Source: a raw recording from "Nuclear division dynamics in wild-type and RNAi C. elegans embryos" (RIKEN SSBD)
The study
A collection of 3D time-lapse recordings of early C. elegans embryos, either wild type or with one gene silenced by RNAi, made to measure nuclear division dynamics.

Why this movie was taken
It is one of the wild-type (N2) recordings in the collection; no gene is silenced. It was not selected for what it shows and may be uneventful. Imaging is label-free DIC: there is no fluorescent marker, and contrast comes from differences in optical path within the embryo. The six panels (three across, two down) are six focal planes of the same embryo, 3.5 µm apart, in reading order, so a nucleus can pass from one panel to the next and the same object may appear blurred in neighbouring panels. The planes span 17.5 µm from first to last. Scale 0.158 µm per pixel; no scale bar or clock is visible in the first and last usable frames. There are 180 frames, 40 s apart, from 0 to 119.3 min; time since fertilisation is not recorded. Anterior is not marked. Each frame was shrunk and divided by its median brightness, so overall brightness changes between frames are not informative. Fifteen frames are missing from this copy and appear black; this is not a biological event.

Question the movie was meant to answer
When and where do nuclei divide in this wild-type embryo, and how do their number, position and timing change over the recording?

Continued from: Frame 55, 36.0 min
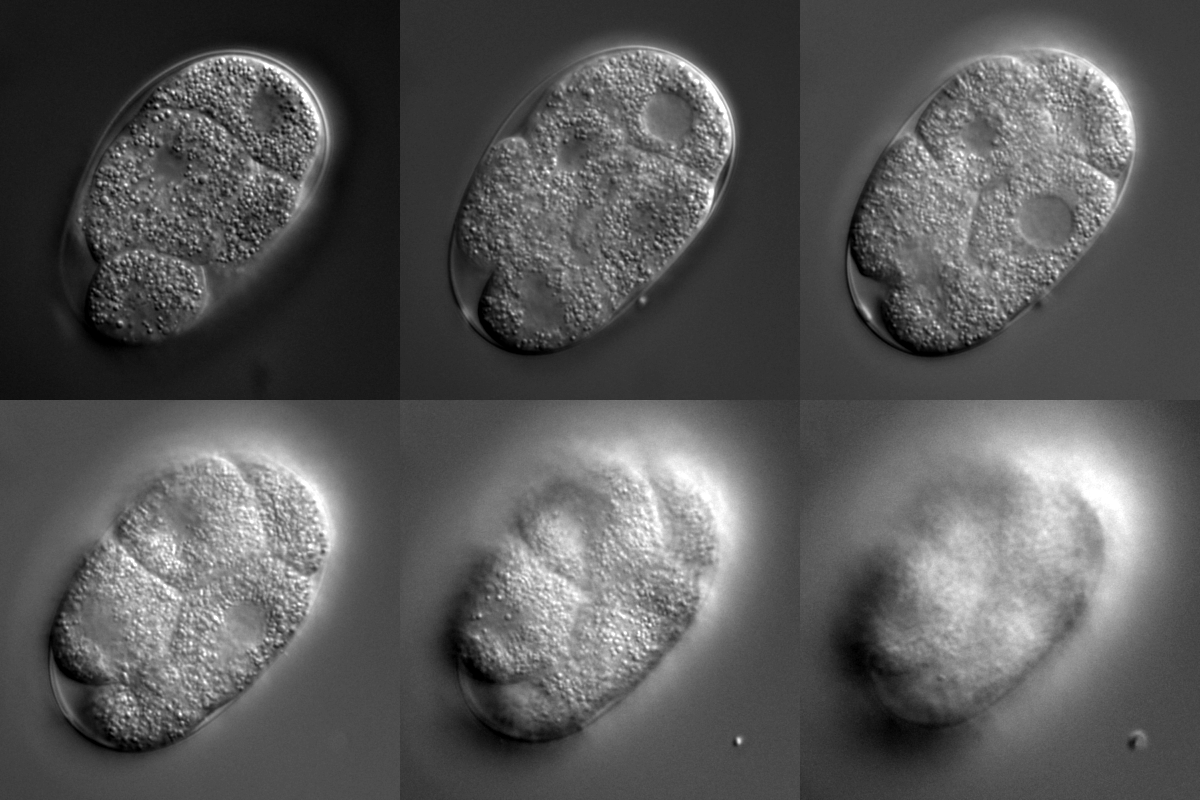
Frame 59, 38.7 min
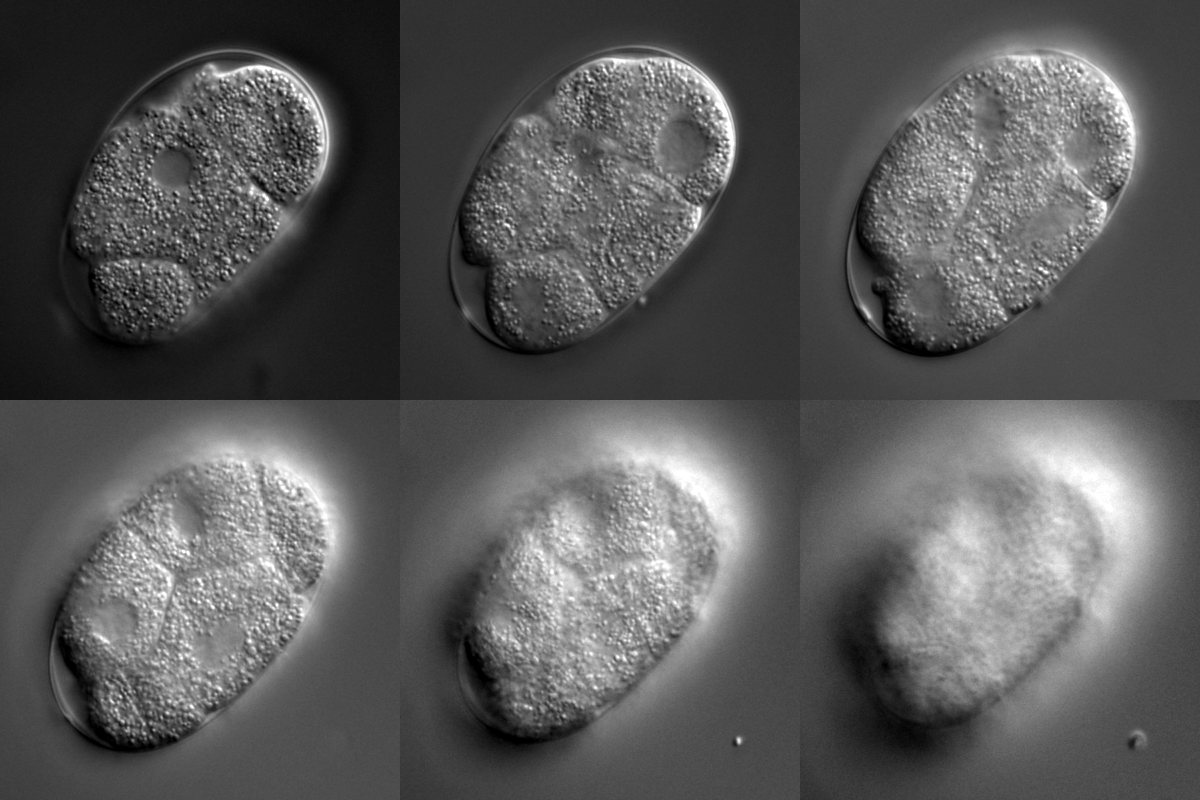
ABa and ABp have now produced four separate-looking AB cells, making a six-cell embryo, while EMS appears to be entering mitosis. Each AB granddaughter has rebuilt its nucleus: ABpl's is a crisp disc in the shallowest plane by 37.3 min, ABal's lies in the second and third planes, and those of ABar and ABpr are in the fourth. ABal remains anterior to ABar, so the left–right skew has outlasted division. The AB surfaces have flattened together, most clearly where the deep notch between ABar and ABpr has closed, probably through post-mitotic relaxation.

EMS's sharp nuclear disc became a diffuse, elongated clearing between about 37.3 and 38.7 min, suggesting envelope breakdown, though partial sinking toward the fourth plane may contribute. That is roughly 5 min after ABa and ABp, so the lag has widened. P2 still has a defined nucleus, now shifted ventrally toward EMS; in other work, P2's nucleus migrates ventrally before its unequal division.

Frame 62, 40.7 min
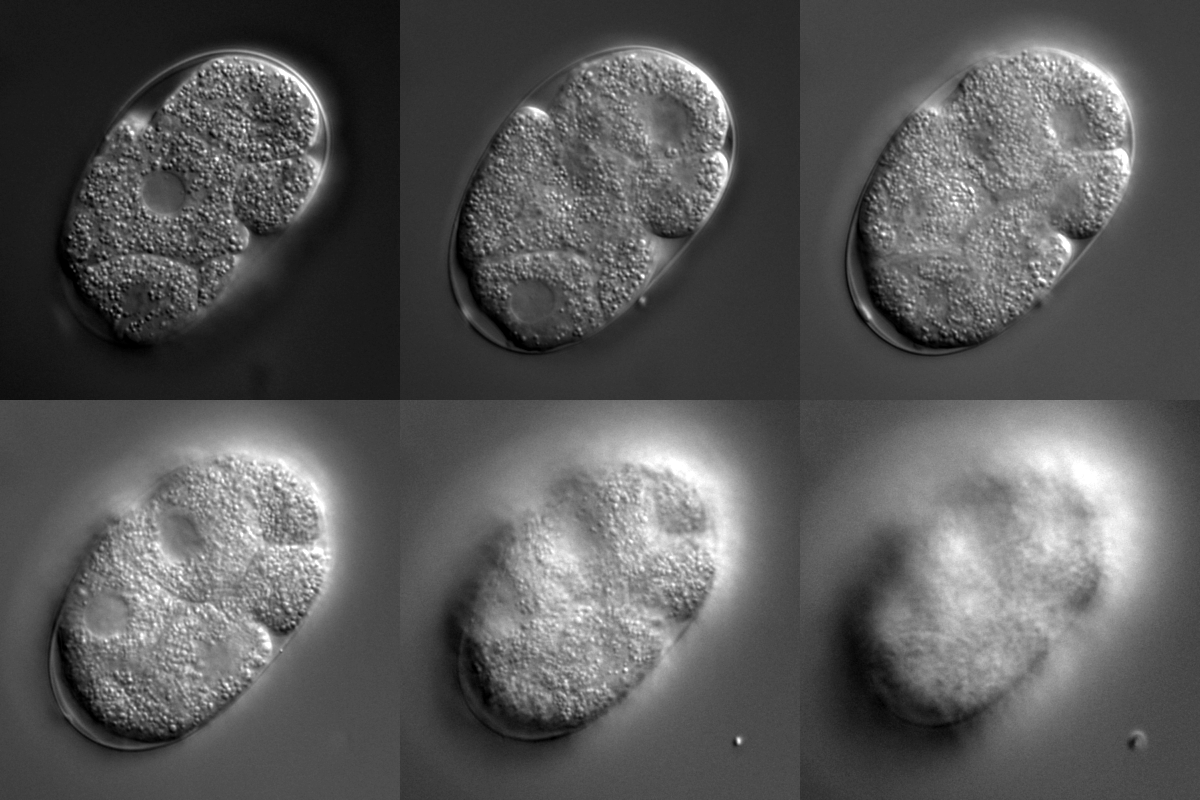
EMS has divided along the embryo's long axis into an anterior MS and a posterior E, bringing the embryo to about seven cells. A ventral notch appeared by 39.3 min and was a deep furrow by 40.0 min. E now bulges as a rounded cell against P2, with the larger MS in front of it, below ABal and reaching into the deeper planes. Closure on the inner side is hard to trace, so a bridge may remain. This speed suggests EMS was already in or near anaphase at 38.7 min, when paired clearings lay in the third and fourth planes. In other work, P2's Wnt and MES-1/SRC-1 signals align this spindle, and the daughter touching P2 becomes the gut founder (PMC11030239); neither signal is visible here.

MS has a soft clearing in the fourth plane and E a fainter one in the third, probably re-forming nuclei. ABpl's nucleus has enlarged, and ABal's is now a crisp disc in the second plane. P2's nucleus was round and sharp at 39.3 min but has since lost its smooth outline and roughly half its clear area, so P2, the last of the original four cells, is probably entering mitosis.

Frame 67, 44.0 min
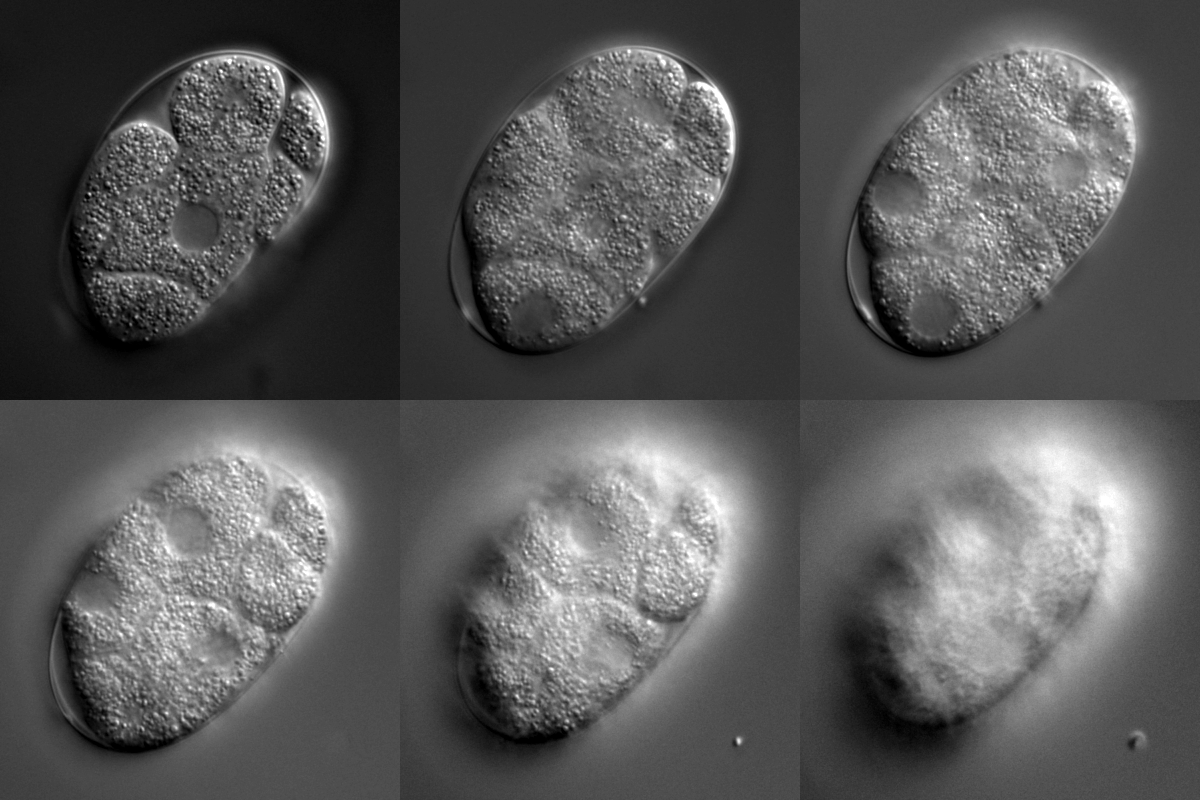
P2 is now dividing unequally, the last of the original four cells to cleave, taking the embryo from seven cells to eight. Its nucleus had dissolved into a broad, stretched clearing by 42.0 min. A cleft cut into the posterior end from 42.7 min and now separates a small ventral lobe, the future P3, from a larger dorsal one, the future C. This comes about 3 min after EMS cleaved, in keeping with the slow germline cycle. Neither daughter shows a re-formed nucleus yet.

Meanwhile the other cells shift. ABpl's nucleus has moved about 5 µm ventrally on the shallow side, ABar's has risen from the fourth plane to the third on the dorsal side, and MS's has become a large, clear disc in the fourth and fifth planes on the ventral side. These directions suggest a partial roll about the long axis. ABpr's nucleus sinks slightly instead, so individual cells are probably moving too.

The cleft between MS and E has largely closed, consistent with post-mitotic flattening, while a deep dorsal notch lies between C and ABar. ABal's nucleus remains round and intact at the anterior end and has moved slightly deeper.

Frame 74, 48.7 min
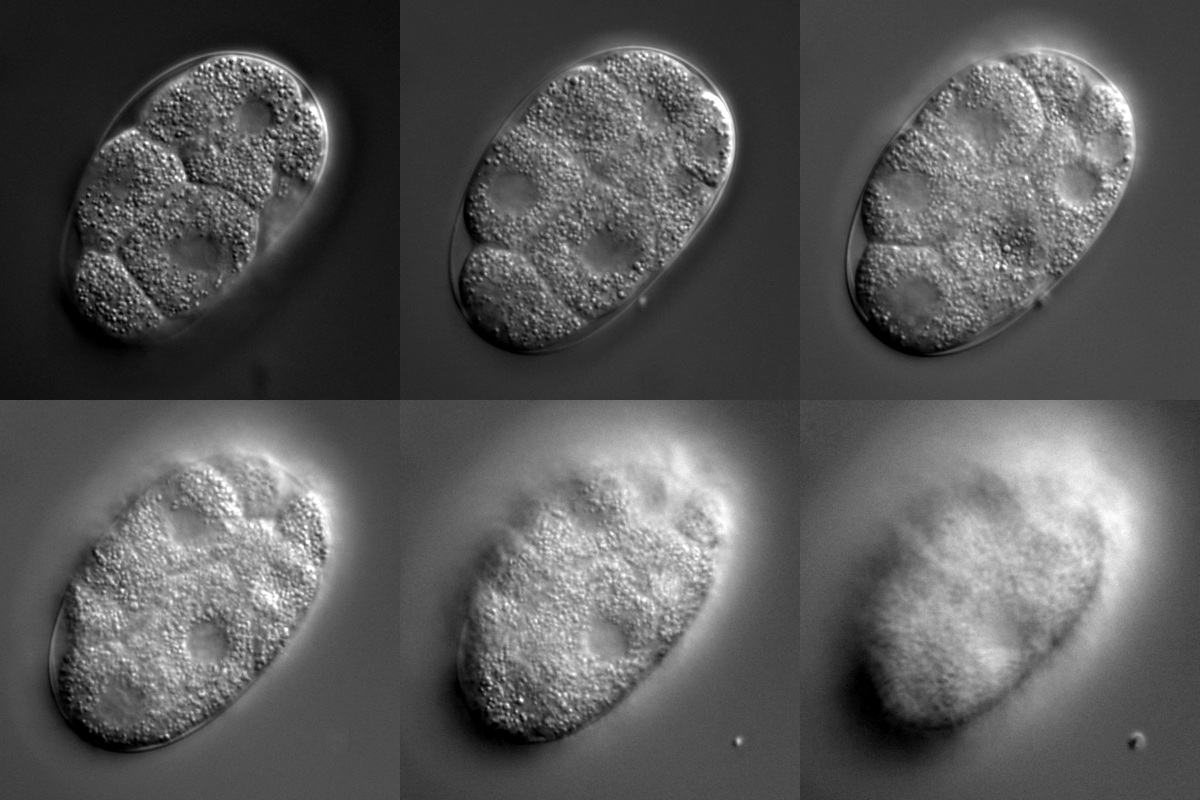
The embryo has reached eight cells: P2 has completed its division into a larger C, dorsal and posterior, and a smaller P3, ventral and posterior. Both daughters have rebuilt nuclei. C's appeared in the second plane by about 45.3 min and is now clear in the shallowest plane, and P3's lies around the third plane. The unequal cut fits renewed PAR-dependent polarity in the germline lineage, which is not itself visible here.

C has flattened against ABar, closing the dorsal notch between them, probably through post-mitotic relaxation. Fluid has collected on the ventral side beside P3 instead. Just anterior to P3, E's nucleus has sharpened, and MS keeps a large disc in the fourth and fifth planes. ABpl has spread ventrally and forward in the shallow planes, and its nucleus has followed, narrowing ABal there.

ABal's nucleus stays anterior, in the third plane. The AB nuclei remain recognisable discs, some softer-edged, with no clear envelope breakdown about 13 min after birth.

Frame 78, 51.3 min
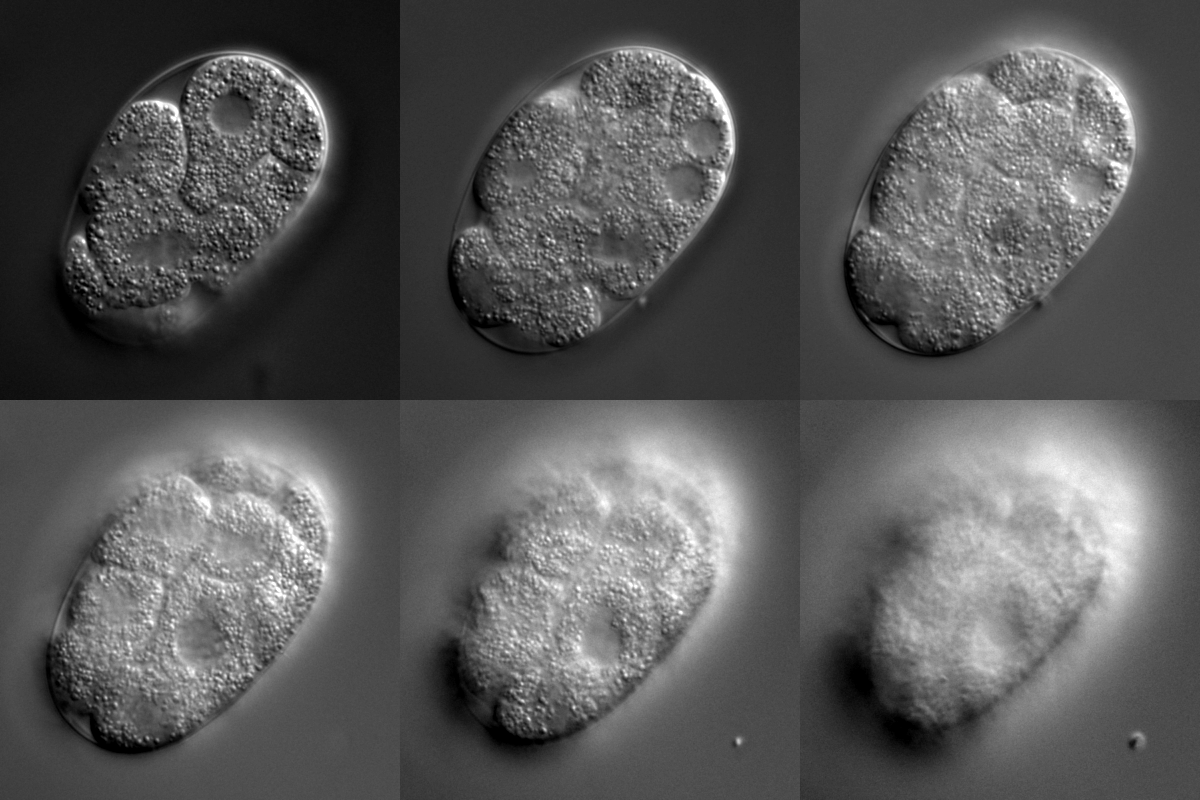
The four AB granddaughters are dividing almost together, about 15 min after their birth, taking the embryo from eight cells toward twelve. Their nuclear discs, already soft in ABpl at 49.3 min, had become ragged or stretched clearings by 50.0–50.7 min, consistent with envelope breakdown and spindle elongation. ABal's anterior surface is now notched, while ABpr has separate clearings flanking an indentation in the fourth plane. Probable ABar shows clearings in the second and fourth planes, suggesting division in depth. ABpl has lengthened, with an incipient notch, but complete separation is not evident.

C, P3, E and MS keep sharp-edged nuclei, so this round is confined to the AB lineage. C has nevertheless become more rounded in the shallow plane, where a cleft has opened beside ABar; rounding and crowding of the dividing cells probably reshape it and redistribute fluid. MS's nucleus is the large ventral disc in the fourth and fifth planes, and E's and P3's lie side by side near the posterior end.

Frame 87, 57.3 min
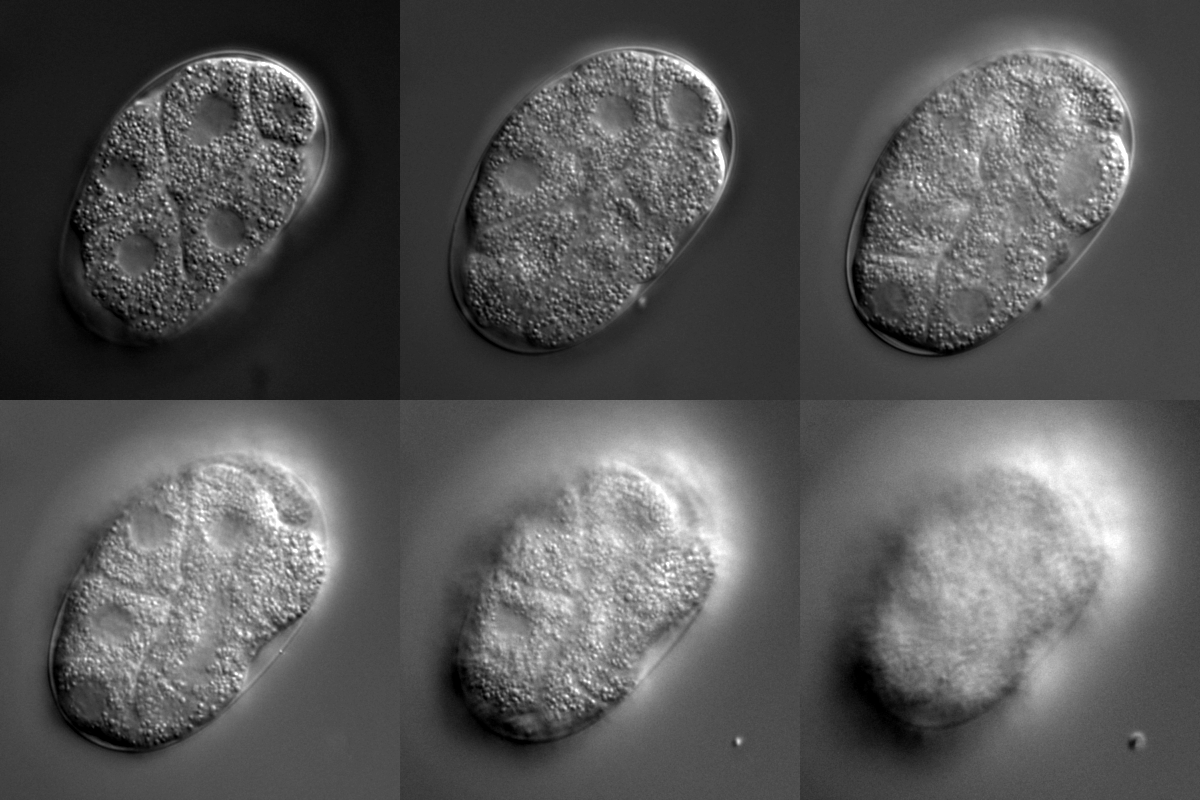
The embryo has reached about twelve cells, and the next round has begun in MS. The AB lineage has finished its division: daughter nuclei reappeared as small clearings by 53.3–54.7 min and have since swollen into discs. I count eight probable AB nuclei, three in the shallowest plane and five in the third and fourth. The last anterior furrow notch lingered until 55.3 min and has now filled in as the cells flattened together, probably through falling cortical tension.

MS kept a large nucleus through 55.3 min. Its edge turned ragged at 56.0 min, and by 56.7 min a granule-poor band stretched along the embryo's long axis in its place, as expected of envelope breakdown followed by anaphase. A ventral indentation has now appeared opposite the middle of this band, probably the start of MS's furrow; daughter nuclei are not yet clear. This comes about 17 min after EMS cleaved.

E's nucleus has enlarged greatly and its edge is softening, but it is still intact, and E has rounded up, opening small gaps at its posterior side since 56.0 min. E thus lags its sister MS, as expected in wild type. C and P3 keep defined nuclei, and P3 has spread into the shallowest plane beside C.

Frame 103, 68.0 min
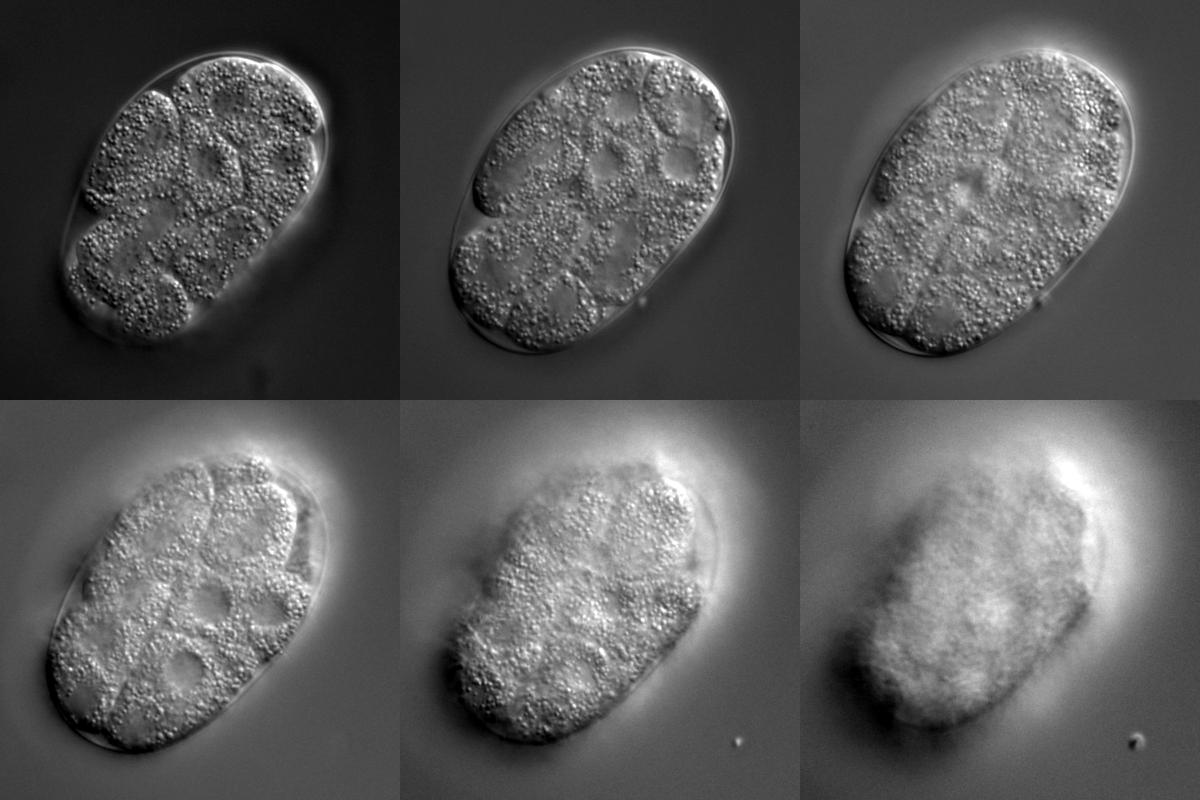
The embryo has gone from twelve to about fifteen cells as MS, E and C divided, and the eight AB cells have now entered mitosis almost together. MS's ventral furrow was deep by 58.0 min. E's nucleus broke down at about 58 min, and a second ventral cleft at 59.3 min marked its cleavage, so E followed MS by roughly 1.5–2 min. C's large nucleus stayed intact until about 60 min; C then lengthened, and a boundary crossed it by about 64.6 min. Small discs posteriorly and ventrally fit re-formed nuclei of these daughters, though some identities are uncertain.

The AB nuclei swelled through 64.6–66.0 min, then gave way to ragged or stretched clearings by 68.0 min, about 17 min after the previous AB round. A deep dorsal notch suggests some cells are rounding or furrowing; complete divisions are not evident.

P3 is entering mitosis at the same time. Its nucleus filled much of the small posterior cell at 65.3 min, became ragged by 66.0–67.3 min and is now a diffuse clearing. That is about 23 min after P2 cleaved, against about 17 min for C, consistent with the slow germline cycle.

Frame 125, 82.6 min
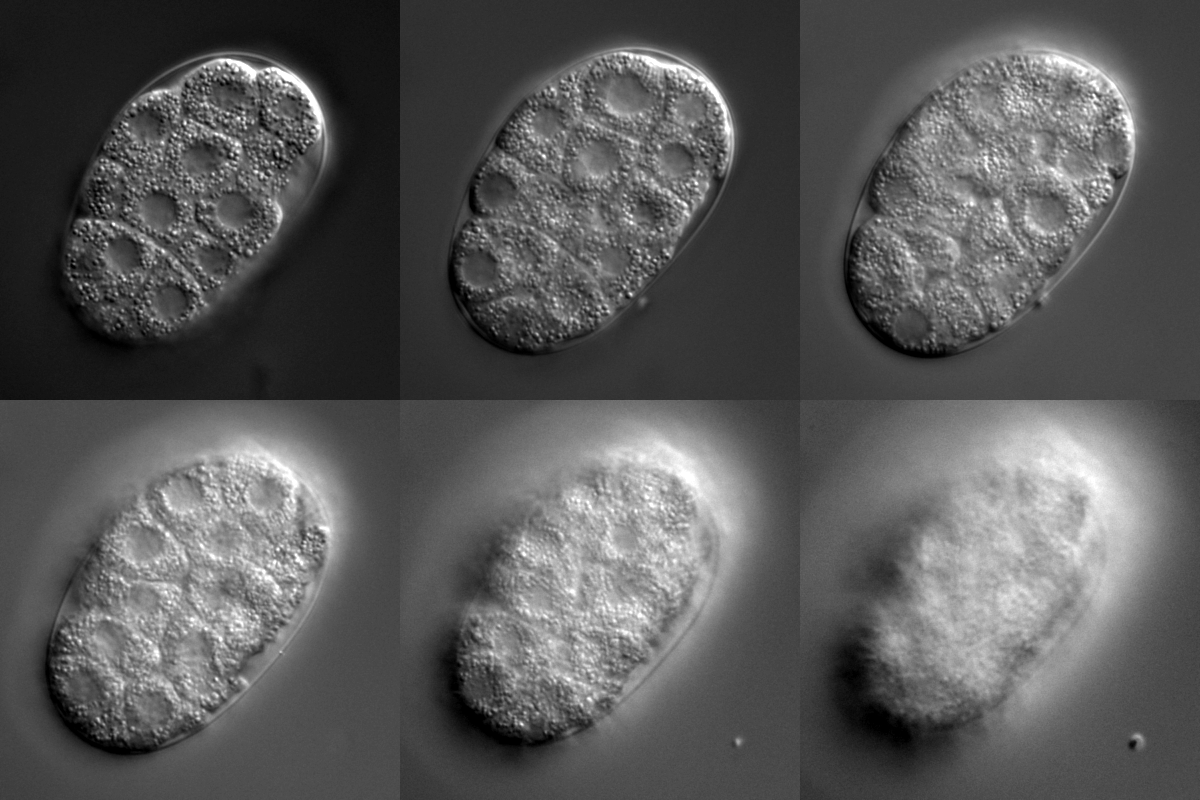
The embryo has passed from about fifteen cells to about 26 as the AB lineage completed another round, P3 divided and the MS daughters followed. AB furrows were cutting in by 68.7 min, and the dorsal notch became shallower as the daughters flattened together. Small AB nuclei were recognisable by about 70.6–72 min and have grown into crisp discs, several packed into the shallowest plane, so this lineage is again in interphase.

P3's clearing stretched at 68.6 min, and by 70.0 min two cells stood in its place: a larger one at the posterior tip in the shallow planes and a smaller one deeper and more ventral. Each had a nucleus by about 71–72 min. Position and size suggest the ventral one is P4, the germline founder, and the other D.

Two large nuclei on the ventral side, fitting MSa and MSp, broke down together at about 77–78 min. Deep clefts isolated rounded lobes there by 80.0 min and have now closed, about 21 min after MS cleaved.

Large nuclei persist posteriorly: a dorsal pair fits the C daughters nearing mitosis, and a deeper, more ventral pair fits Ea and Ep, still in interphase about 23 min after E cleaved. In other work the E daughters are the first cells to gain a gap phase (PMC4309120). Their inward movement is not yet demonstrable.

